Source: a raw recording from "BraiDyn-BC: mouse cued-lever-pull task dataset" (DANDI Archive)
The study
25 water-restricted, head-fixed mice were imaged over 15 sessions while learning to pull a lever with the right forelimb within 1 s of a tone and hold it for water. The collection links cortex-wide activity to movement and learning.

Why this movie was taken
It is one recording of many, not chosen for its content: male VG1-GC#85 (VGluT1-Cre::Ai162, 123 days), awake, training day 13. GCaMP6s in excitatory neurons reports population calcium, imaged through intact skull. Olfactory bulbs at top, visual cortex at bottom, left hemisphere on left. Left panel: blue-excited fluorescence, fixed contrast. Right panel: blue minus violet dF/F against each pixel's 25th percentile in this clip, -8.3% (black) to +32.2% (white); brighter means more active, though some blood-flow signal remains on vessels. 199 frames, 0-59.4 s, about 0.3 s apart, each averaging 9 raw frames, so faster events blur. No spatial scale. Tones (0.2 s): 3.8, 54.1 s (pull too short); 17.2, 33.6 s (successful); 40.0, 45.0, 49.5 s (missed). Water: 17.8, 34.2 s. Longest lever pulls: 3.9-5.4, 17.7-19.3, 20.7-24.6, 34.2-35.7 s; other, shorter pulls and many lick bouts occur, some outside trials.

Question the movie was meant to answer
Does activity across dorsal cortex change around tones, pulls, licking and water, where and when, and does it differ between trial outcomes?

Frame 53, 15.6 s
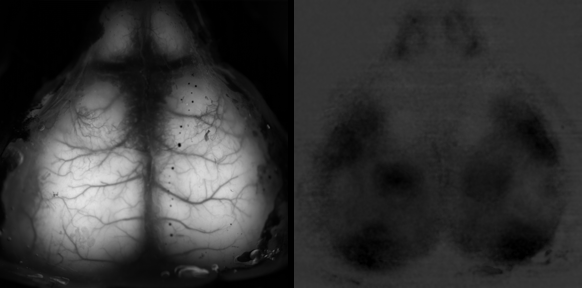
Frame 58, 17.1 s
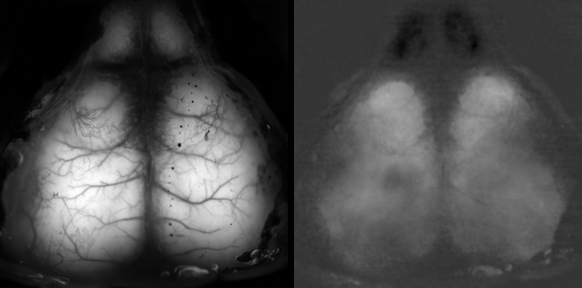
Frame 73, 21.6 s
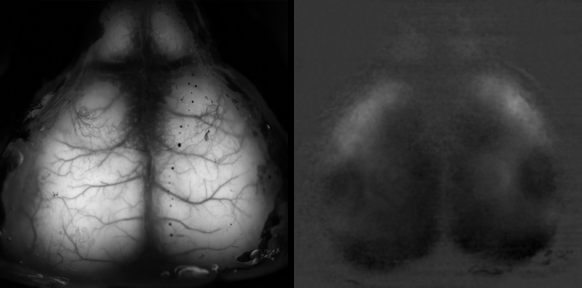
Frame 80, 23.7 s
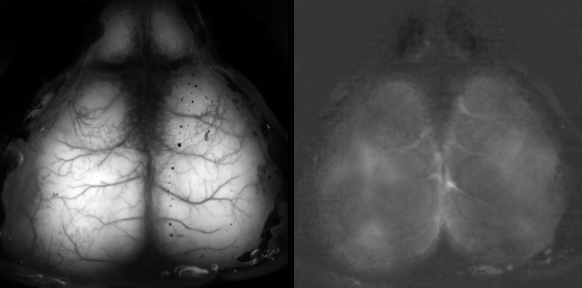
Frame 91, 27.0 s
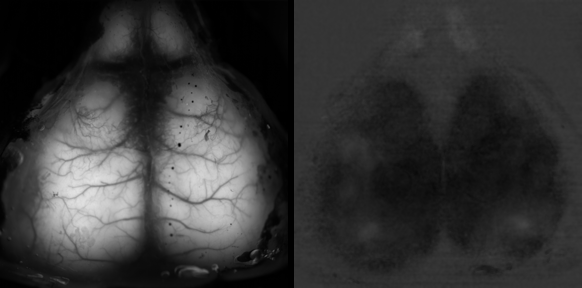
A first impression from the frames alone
Isolated bilateral anterolateral bands during a long lever hold. Seen: at 21.6-21.9 s two mirror-image bands along anterolateral cortex are the only strongly raised areas, while limb, midline and especially posterior visual cortex are below baseline. The longest pull (20.7-24.6 s) is in progress and no lick has been sensed since 18.9 s. The bands fade by 22.8 s while the hold continues (notes). Established: this position overlaps jaw and mouth motor cortex mapped in other mice. Inference: candidates are swallowing or jaw movement, withheld licking while awaiting water, or the early part of an isometric hold. It is the clearest pattern here that neither the whisker-frontal nor the limb state explains.

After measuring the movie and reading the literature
Outer-front cortex briefly outlasts the rest
Once in a one-minute film, two outer-front strips of a mouse's cortex stayed active for about a second while the rest went quiet; similar moments occur without any lever pull and no more often than ordinary fluctuations would give, so this is not a sign of holding the lever.

What cannot be tested comes first: no face video, lever force or violet channel was available, so the cause is open. The test for a special recurring state could be run, and it came out against it.

The observation itself is real. In one episode, 21.0-22.2 s, two mirror-image strips along the outer front of the cortex stay raised, and in two frames nothing else clearly is. The strips hold at 5-6% against noise of about 0.8%. The image does not move, and blue fluorescence alone shows the same rise. Averaging cannot easily have made it, since it lasts five frames and survives 0.9 s averaging. The words 'below baseline' are less safe: with a lower baseline the rest of cortex sits slightly above zero, though the contrast remains.

The strips are not unusually active; they reach nearly 11% at 16.8 s. They stand out largely because limb activity collapses from about 20%. The rear is already high at 20.4 s and the front rises from 19.2 to 21.3 s, starting before the 20.7 s pull; the signal then fades midway through it. Only 1 of the 4 longest pulls shows the pattern.

All 5 other movies contain stand-alone moments, 18 episodes in all, including 7 in the same mouse resting before training with no pull. Of 30 frames, 29 lie outside recorded pulls and licks, partly because the test demands quiet cortex. However, most are single frames, only 7 of 18 match the original shape well, and surrogate movies with the same spatial covariance give as many episodes or more. Medial frontal and visual regions stand alone too. The 7 shape matches exceed about 1.6 expected, but this leans on one roughly aligned mouse. So lever holding is unsupported, and a special recurring state is unproven.

The position resembles the strip between published tongue-jaw motor and sensory sites, the nearest result I opened. That label is inferred from rough scaling. An unsensed mouth movement remains a plausible trigger. Withheld licking is less likely: the pull was outside a trial, and tongue-jaw cortex was transiently suppressed early in a delayed-lick task, though it rose later.

The source paper reports pull-aligned averages, not this pattern, as far as read. My conclusion is that this is an ordinary regional fluctuation caught during a long pull. Aligning the strip with the dataset's own jaw and tongue tracking over many sessions would settle whether the mouth was moving.

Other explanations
1. Unsensed mouth or face movement as trigger: about 45%; compatible with the main explanation. For: position resembles published tongue-jaw sites (inferred from rough scaling, no bregma). Load sensor in the main episode is 0.6 against a clip median 0.95, which neither supports nor excludes a small face movement. Untested.
2. Withheld licking while awaiting water: about 5%. Against: outside a trial (no tone 17.2-33.6 s), occurs in pre-training rest, and tongue-jaw cortex was transiently suppressed after the cue in a delayed-lick task. In that task it later rose with preparatory movements, so this is not decisive.
3. Early isometric hold or lever force: about 5%. Against: 1 of 4 longest pulls, begins before it, bilateral, seen with no pulls. The 5 frames of the main episode do lie inside the pull, but that is one event, with 28% of the clip spent pulling.
4. Unequal GCaMP6s decay alone: about 15%. For: strip is nearly flat at 5-6% while limb falls. Against: front-half rise.
5. Blood flow, motion or display: about 3%. Against: blue alone agrees, no shift, not vessel-shaped. Baseline choice does affect the 'below baseline' wording.

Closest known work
Nearest opened: PMC6859494 (Mayrhofer 2019; passages). Same: tongue-jaw motor and sensory sites in anterolateral mouse cortex, including by wide-field calcium imaging, with neurons responding during small jaw movements. Differs: left hemisphere, stimulus-evoked maps under light anaesthesia. Left as new: only the description of a bilateral strip outlasting the rest of cortex in one awake movie.
PMC8285666 (Esmaeili 2021; passages). Same: wide-field orofacial signals, brief suppression then preparatory rise. Differs: cued delayed licking.
PMC9671502 (passages). Same: wide-field imaging with self-initiated lever pulls. Differs: reports motor and limb cortex before pulls; no such band in passages read.
PMC10645427 (passages). Same: wide-field cortical motifs, here linked to neuron and facial-nerve spiking. Differs: this band not in passages read.
PMC5328594 (abstract only): spontaneous cortical motifs in awake and anaesthetised mice.
PMC13738511 (only abstract-length text): rest-derived modes and cued pulls; band not mentioned there.

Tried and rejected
A distinct recurring state (my earlier reading): not supported. Surrogates match or exceed episode counts (main 1 observed, surrogate median 2; day 12 5 and 3; pre-training rest 7 and 7; other mice 1 and 4, 3 and 3, 2 and 4). These surrogates assume stationary Gaussian signals on 40 components. The main movie's own template match (r 0.98) is circular and was not counted.
Template correlation as proof: rejected. Ordinary main-movie frames find median best matches of 0.78-0.88 elsewhere; the band's own best is below that median in 2 of 5 movies (0.86 against 0.88; 0.77 against 0.78) and only slightly above it in another (0.81 against 0.80).
Uniqueness of the band: rejected. Medial frontal 10 frames against band 5 in the main movie; visual 9 against band 8 on day 12 and 9 against 11 at rest.
Baseline: at the 10th percentile, episodes fall to 2, 4, 0, 1, 0 in the other movies and the frames 72-75 no longer pass; at the 40th and 50th, frames 72-74 pass and counts mostly rise.
0.9 s averaging: 2, 2, 0, 2, 0 episodes remain in the other movies.
Pull link by time shift: no movie reached significance; fraction of shifts at or below observed is 0.75, 0.84, 0.92, 0.25, 0.39. Licks: less band-like in the main movie only.
Image motion and violet origin: no support.

